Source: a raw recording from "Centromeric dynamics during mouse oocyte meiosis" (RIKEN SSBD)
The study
A collection of confocal time-lapses of mouse oocytes in meiosis, concerning SUMO, PIAS ligases, Sgo2 and PP2A at centromeres, and centromeric cohesion.

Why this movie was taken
It is one of four recordings listed here of oocytes expressing mNeonGreen-PIAS(dn)-Rec8f-CENP-C, a dominant-negative PIAS tethered to kinetochores through what is, by its name, a cleavable Rec8 fragment. Four others use a version named as non-cleavable (nc), apparently for comparison. Left panel: fluorescence, with the fusion in green and H2B-mCherry (chromosomes) in magenta, a maximum projection of 10 planes 2.6 µm apart, so depth is lost. Right panel: transmitted light, middle plane only. 161 frames, about 5.86 min apart, 0 to 937.1 min; 0.119 µm per pixel, field 30 µm. The meiotic stage at the first frame is not recorded, and no treatment time is given. Whole-field jumps are probably microscope re-centring. Images are smoothed, gamma 0.8, with one fixed contrast per channel, so a weak channel may show mostly background; bleaching is uncorrected. One frame is missing and black. The recording was not chosen for its content and may be uneventful.

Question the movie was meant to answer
In an oocyte expressing the cleavable-named fusion, where and when is green signal detectable, and how do the chromosomes behave over time?

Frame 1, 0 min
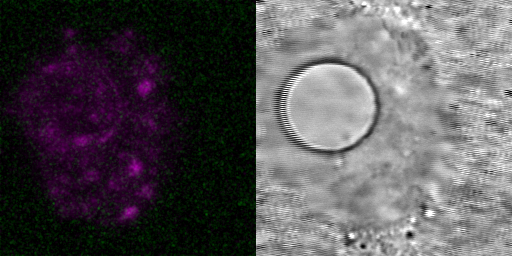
The oocyte is still in prophase I arrest, with an intact germinal vesicle. Transmitted light shows the single large nucleolus, about 11 µm across, set in smooth nucleoplasm against granular cytoplasm. H2B-mCherry shows decondensed chromatin filling the nucleus, with no individual bivalents. The few brighter clumps are probably chromocentres, where pericentromeric heterochromatin clusters; some chromatin lines the nucleolar edge, but a complete ring is not evident.

In mouse oocytes generally, resumption dissolves the envelope and condenses 20 bivalents, which a spindle aligns. At anaphase I, separase cleaves Rec8 cohesin along the arms, while Sgo2-PP2A keeps centromeric Rec8 dephosphorylated and resistant, so sister chromatids stay paired until meiosis II. PIAS ligases promote SUMO attachment.

Here, CENP-C should carry dominant-negative PIAS to kinetochores and disturb SUMOylation there. The Rec8 fragment is presumably a separase-sensitive link: cutting it would release mNeonGreen-PIAS(dn) around anaphase I, confining the disturbance largely to meiosis I, whereas the non-cleavable version would stay.

No mNeonGreen foci stand out at the chromocentres; only fine speckle appears, extending beyond the nucleus like detector noise. The fusion may be scarce, not yet made, or too dim at this contrast, so its absence cannot be concluded.

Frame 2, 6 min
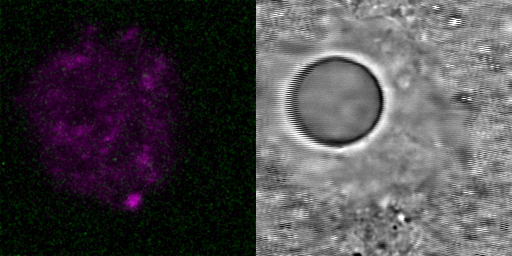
The oocyte is still arrested with its germinal vesicle intact. The nucleolus keeps its size and sharp, round outline, whereas in mouse oocytes it usually disperses around the time the envelope breaks down. Its flip from bright to dark interior is a change of focus, which does not indicate any change in its composition.

The H2B-mCherry clumps have a different arrangement: one chromocentre at the nuclear edge stays bright, while others look dimmer or displaced. The nucleus may have turned or moved in depth relative to the sampled planes. In mouse oocytes, cytoplasmic actin activity is known to jostle the nucleus, but stage or focus drift could account for much of this too. The chromatin remains diffuse across the nucleus, with no separate bivalents, so condensation is not evident.

mNeonGreen still shows only scattered speckle with no foci on the chromatin, so fusion loaded at centromeres is still not detectable.

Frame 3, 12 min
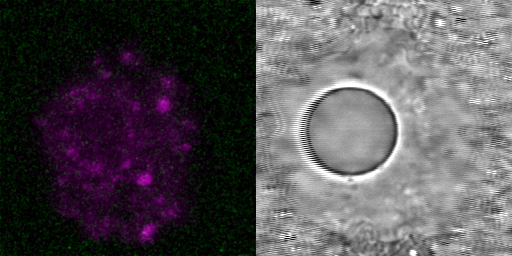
The oocyte stays in prophase I arrest. The nucleolus keeps its roughly 10 µm diameter and sharp rim, and smooth nucleoplasm still separates it from granular cytoplasm. The nucleolus, the chromocentre at the nuclear edge and a nearby cytoplasmic granule have shifted by about the same amount, so the displacement is probably a field shift rather than nuclear migration or turning.

Several H2B-mCherry chromocentres now look more compact and brighter against the diffuse chromatin, mostly where fainter clumps lay before. This could be early chromatin condensation, which in mouse oocytes begins around envelope breakdown. With the nucleolus intact and the nuclear territory no smaller, however, a better focus on these clumps is just as likely. No individual bivalents are resolved, and a dimmer patch over the nucleolus fits its exclusion of most chromatin.

mNeonGreen shows no foci at the sharper chromocentres, so kinetochore loading of the fusion remains undetected.

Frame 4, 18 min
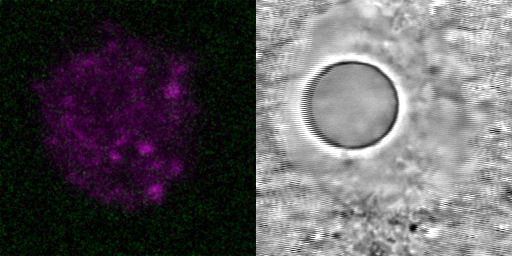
The oocyte is still arrested in prophase I: the nucleolus keeps its roughly 10 µm diameter and unbroken rim. It and a nearby cytoplasmic granule shift together by about 3 µm, so most of the displacement is probably a field shift.

The chromatin does not follow as a rigid block. If the three brightest H2B-mCherry chromocentres are the same ones as before, they have moved unequally, and the outer two now lie about 12 rather than 15 µm apart in projection. The chromatin territory is much less altered, so nuclear turning or local chromatin movement is more likely than general contraction. Cytoskeletal jostling could drive this, but projection hides the depth component.

Several clumps are fainter or more diffuse again, which weakens the idea that condensation had begun at 12 min; focus or orientation explains it better. No bivalents are resolved, and mNeonGreen still shows no foci on the chromocentres.

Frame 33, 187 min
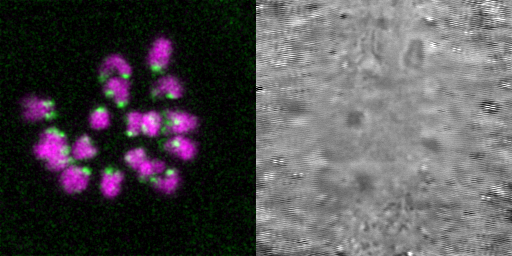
The oocyte has resumed meiosis and is now probably in prometaphase I. From about 40 min the chromatin drew into clumps and strands around the still intact nucleolus. The nucleolus then dispersed between 82 and 88 min while the smooth nuclear outline broke up, so the germinal vesicle broke down about then. Chromatin has since condensed into separate bodies, several recognisable as bivalents, and H2B-mCherry shines brighter with this compaction, perhaps helped by continued expression.

mNeonGreen fusion became distinct as foci at 94 min and was near full brightness by 105-117 min. The foci sit at chromosome ends, where mouse telocentric chromosomes carry their centromeres; one arched bivalent has a focus at each tip, as expected for two homologues' centromeres joined through their arms. CENP-C targeting therefore appears to work. Loading within about 20 min of breakdown suggests that existing fusion reached or accumulated on kinetochores, although new synthesis is not excluded.

The chromosomes were tightly clustered at 94-105 min, then spread to about 20 µm without a plate, still shifting individually over the last 23 min. Many peripheral ones point their centromeres inward, which suggests kinetochores engaging a central microtubule mass, though the spindle is unlabelled. Homologues have not segregated and foci persist, consistent with a still uncut Rec8 link.

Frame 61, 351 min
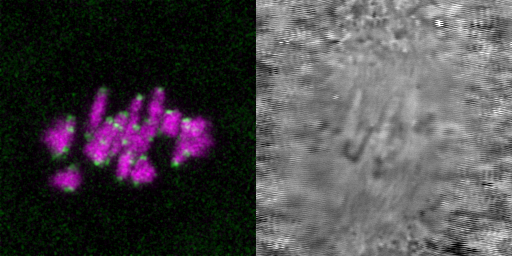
The oocyte has built a bipolar spindle and is probably in late prometaphase I, with many bivalents bioriented. Transmitted light now shows fine fibres running through a granule-poor zone, and the bivalents have gathered across it: their spread along the fibre axis has fallen from about 19 to 12 µm, while the width stays near 20 µm.

Several bivalents are stretched parallel to the fibres, with mNeonGreen fusion at opposite ends; one spans about 6 µm. This suggests that homologous centromeres are pulled toward opposite poles while arm cohesion distal to the crossovers still resists, replacing the earlier inward-facing arrangement. Alignment is incomplete: bivalents sit at staggered heights, one lags off the band, and their relative positions still shift over the last 23 min without tightening into a plate.

No homologues have clearly separated. The fusion remains centromeric, so its Rec8 link appears largely uncut. Its foci look somewhat smaller and dimmer, which bleaching, focus or stretching could explain; partial loss is not excluded.

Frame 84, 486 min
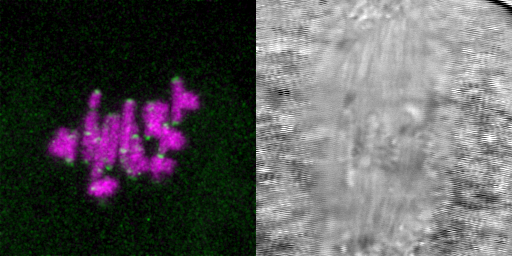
The oocyte remains in meiosis I with an established bipolar spindle but still no tight metaphase plate. The spindle has matured: its fibres are straighter, and the granule-poor zone along its axis has lengthened from roughly 21 to 26 µm, suggesting elongation, although focus affects this. The cell edge now enters the field about 20 µm from the bivalents, whereas none was in view at 351 min, so the spindle has probably moved toward the cortex in preparation for an asymmetric division. Bivalents occupy about 14 µm along the axis, no tighter than the earlier 12 µm, with some still displaced toward either pole.

Several bivalents are drawn into rods about 6-7 µm long, and one has a thin waist below its centromeric tip. That tip looked detached 6 min earlier but is joined again now, so it does not show homologue separation. Kinetochores are probably pulling against arm cohesion. The displaced bivalents may be unstably attached, which could help maintain checkpoint signalling, but that is not measured here.

mNeonGreen fusion persists at centromeres and has faded only gradually, by about a fifth since 351 min, so complete release has not occurred and bleaching or slow turnover could explain the loss. The cytoplasmic haze has risen while homologues are still joined, so separase release at anaphase cannot be its source so far.

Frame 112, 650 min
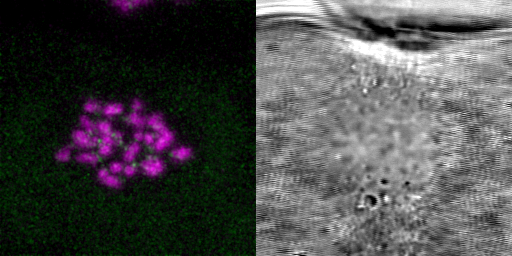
The oocyte has gone through anaphase I, extruded a first polar body and is entering meiosis II. The bivalents still formed one band at 527 min; by 533 min homologues had parted into two sets at least 16 µm apart, and by 539 min at least 22 µm. Separase has therefore presumably cut arm cohesion. One set entered a bulging polar body as a furrow closed between the two, with no chromosome bridge evident. The retained set shrank to a mass about 8 µm across by 580 min, with fibres running from it toward the polar body, and stayed condensed without forming a visible nucleus.

Small bodies emerge again from about 627 min, loosening over the last 23 min from about 13 by 7 µm into a scatter about 16 by 10 µm. The granule-poor zone is rounder, without clear long fibres, so a meiosis II spindle is probably still assembling. Some bodies look paired, but overlap prevents separating intact dyads from single chromatids, so the state of centromeric cohesion is unresolved.

mNeonGreen foci lost about half their contrast between the frames on either side of homologue separation and stayed dim, whereas H2B-mCherry dipped less and recovered as the chromosomes compacted. Cleavage of the Rec8 link fits this timing better than steady bleaching, though a change of depth may add to it. Weak foci persist on many chromosomes, so some fusion is uncut or newly loaded. The cytoplasmic haze shows no step at the division, so released fusion is not detectable there.

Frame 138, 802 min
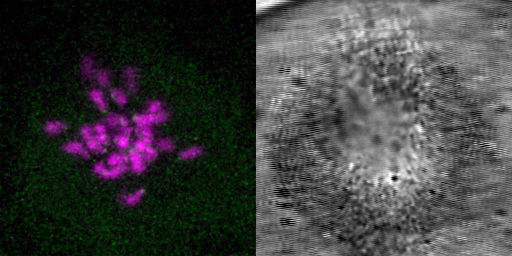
The oocyte still has not aligned its chromosomes, about 4.5 h after its homologues separated. They first rounded up into a group about 13 µm across at 668 min, but from about 691 min single bodies repeatedly moved out, some lying 4-7 µm clear of the group by 773-791 min, and the scatter now spans about 19 by 17 µm. The granule-poor zone is smaller, rounded and without clear long fibres, so a stable bipolar spindle is not evident, although only one plane is seen.

Movement continues: over the last 12 min one body at the group's side has moved about 2.5 µm outward. An outlier keeps an mNeonGreen focus on its inward end, suggesting its kinetochore may face central microtubules. Single chromatids align poorly because they lack a sister for balanced tension, so lost centromeric cohesion could explain the scatter. The resolvable H2B lobes are too overlapped to tell sister arms of one dyad from separate chromatids, however, and a defective or immature spindle is equally possible.

Fusion foci remain faint but present, so some fusion is uncut or newly loaded. The polar body chromatin is out of view; drift or rotation is likely, but polar-body retraction cannot be excluded.

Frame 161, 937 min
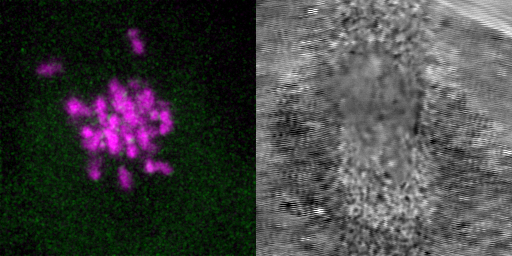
The oocyte ends the recording with its chromosomes still unaligned, almost 5 h after it apparently entered meiosis II, when mouse oocytes have usually formed a metaphase II plate. Most chromosomes have drawn into a rounded cluster about 13 µm across, but this is gathering rather than alignment. Over the last 23 min, one body moved from the cluster's edge to about 3-4 µm farther out, another stayed isolated, and others reshuffled.

Microtubules or motors therefore probably still move chromosomes without holding them at an equator. The granule-poor zone is longer than before, about 10 by 14 µm, hinting at spindle elongation, yet clear poles are not evident. Premature loss of centromeric cohesion, perhaps from impaired Sgo2-PP2A protection, would explain persistent failure to biorient, but chromatids cannot be counted and a spindle defect remains possible.

Weak mNeonGreen-PIAS(dn) foci persist on chromosomes, so clearance from centromeres appears incomplete. Linking the fusion to misalignment requires the control recordings.

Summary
The oocyte began in prophase I, its germinal vesicle and nucleolus intact. Chromatin drew together from about 40 min, the nucleolus dispersed between 82 and 88 min, and centromeric fusion foci were distinct from 94 min. By 187 min, separate bivalents carried foci at their centromeric ends, many facing inward. By 351 min, a bipolar spindle had gathered them into a 12 µm band and stretched several with centromeres at opposite ends, suggesting kinetochore pulling against arm cohesion. The spindle then probably moved toward the cortex, with no tight plate by 486 min.

Homologues separated between 527 and 533 min, about 7.4 h after envelope breakdown, and one set left in a first polar body. The retained chromosomes compacted to about 8 µm, loosened again from about 627 min, scattered by 802 min and partly regathered by 937 min without aligning. Defective centromeric cohesion or a faulty or slow spindle could explain this.

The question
Largely answered for where and when. No mNeonGreen foci are detectable from 0 to 82 min. They appear at centromeres within about 10 min of envelope breakdown, peak near 120-190 min, fade gradually to roughly half by 500 min, then drop by about half again across homologue separation and stay weak to 937 min. In one oocyte with the non-cleavable fusion, foci also dipped at anaphase but recovered almost fully within minutes, which supports cleavage of the Rec8 link here. That oocyte's foci later became equally faint, and the other non-cleavable one examined was ambiguous, so this is support rather than proof.

Chromosomes condense, biorient incompletely, divide, and then fail to hold an equator for nearly 7 h. This cannot be assigned to the cleavable or the non-cleavable fusion from the recordings compared: one non-cleavable oocyte formed a band within about 3 h of division, another stayed scattered for hours, and two cleavable ones differed likewise. Whether sister chromatids separated early remains unresolved.

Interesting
1. Some isolated bodies at 937 min look two-lobed. They could be dyads whose sisters remain joined, which would argue against complete cohesion loss. Confidence is low: a bent chromatid or overlap looks similar, and the number of resolvable lobes does not distinguish dyads from chromatids. Chromosome spreads with centromere and Rec8 staining would test this.

2. Cytoplasmic mNeonGreen-channel haze begins to rise after about 350 min, before homologues separate, and shows no step at division. The non-cleavable oocytes brighten similarly. Continued synthesis of fusion, autofluorescence or the chromosomes' nearness to the surface is therefore more likely than separase release. I am fairly sure of the rise and its timing, not of its source; uninjected oocytes would help.

3. Centromeric fusion dims steadily through meiosis I, and it does so in non-cleavable oocytes too. Early cutting of the link is therefore unlikely to be the main cause; bleaching or kinetochore turnover is more probable. Confidence is good for the dimming and moderate for the cause. FRAP or sparser imaging would separate the two.

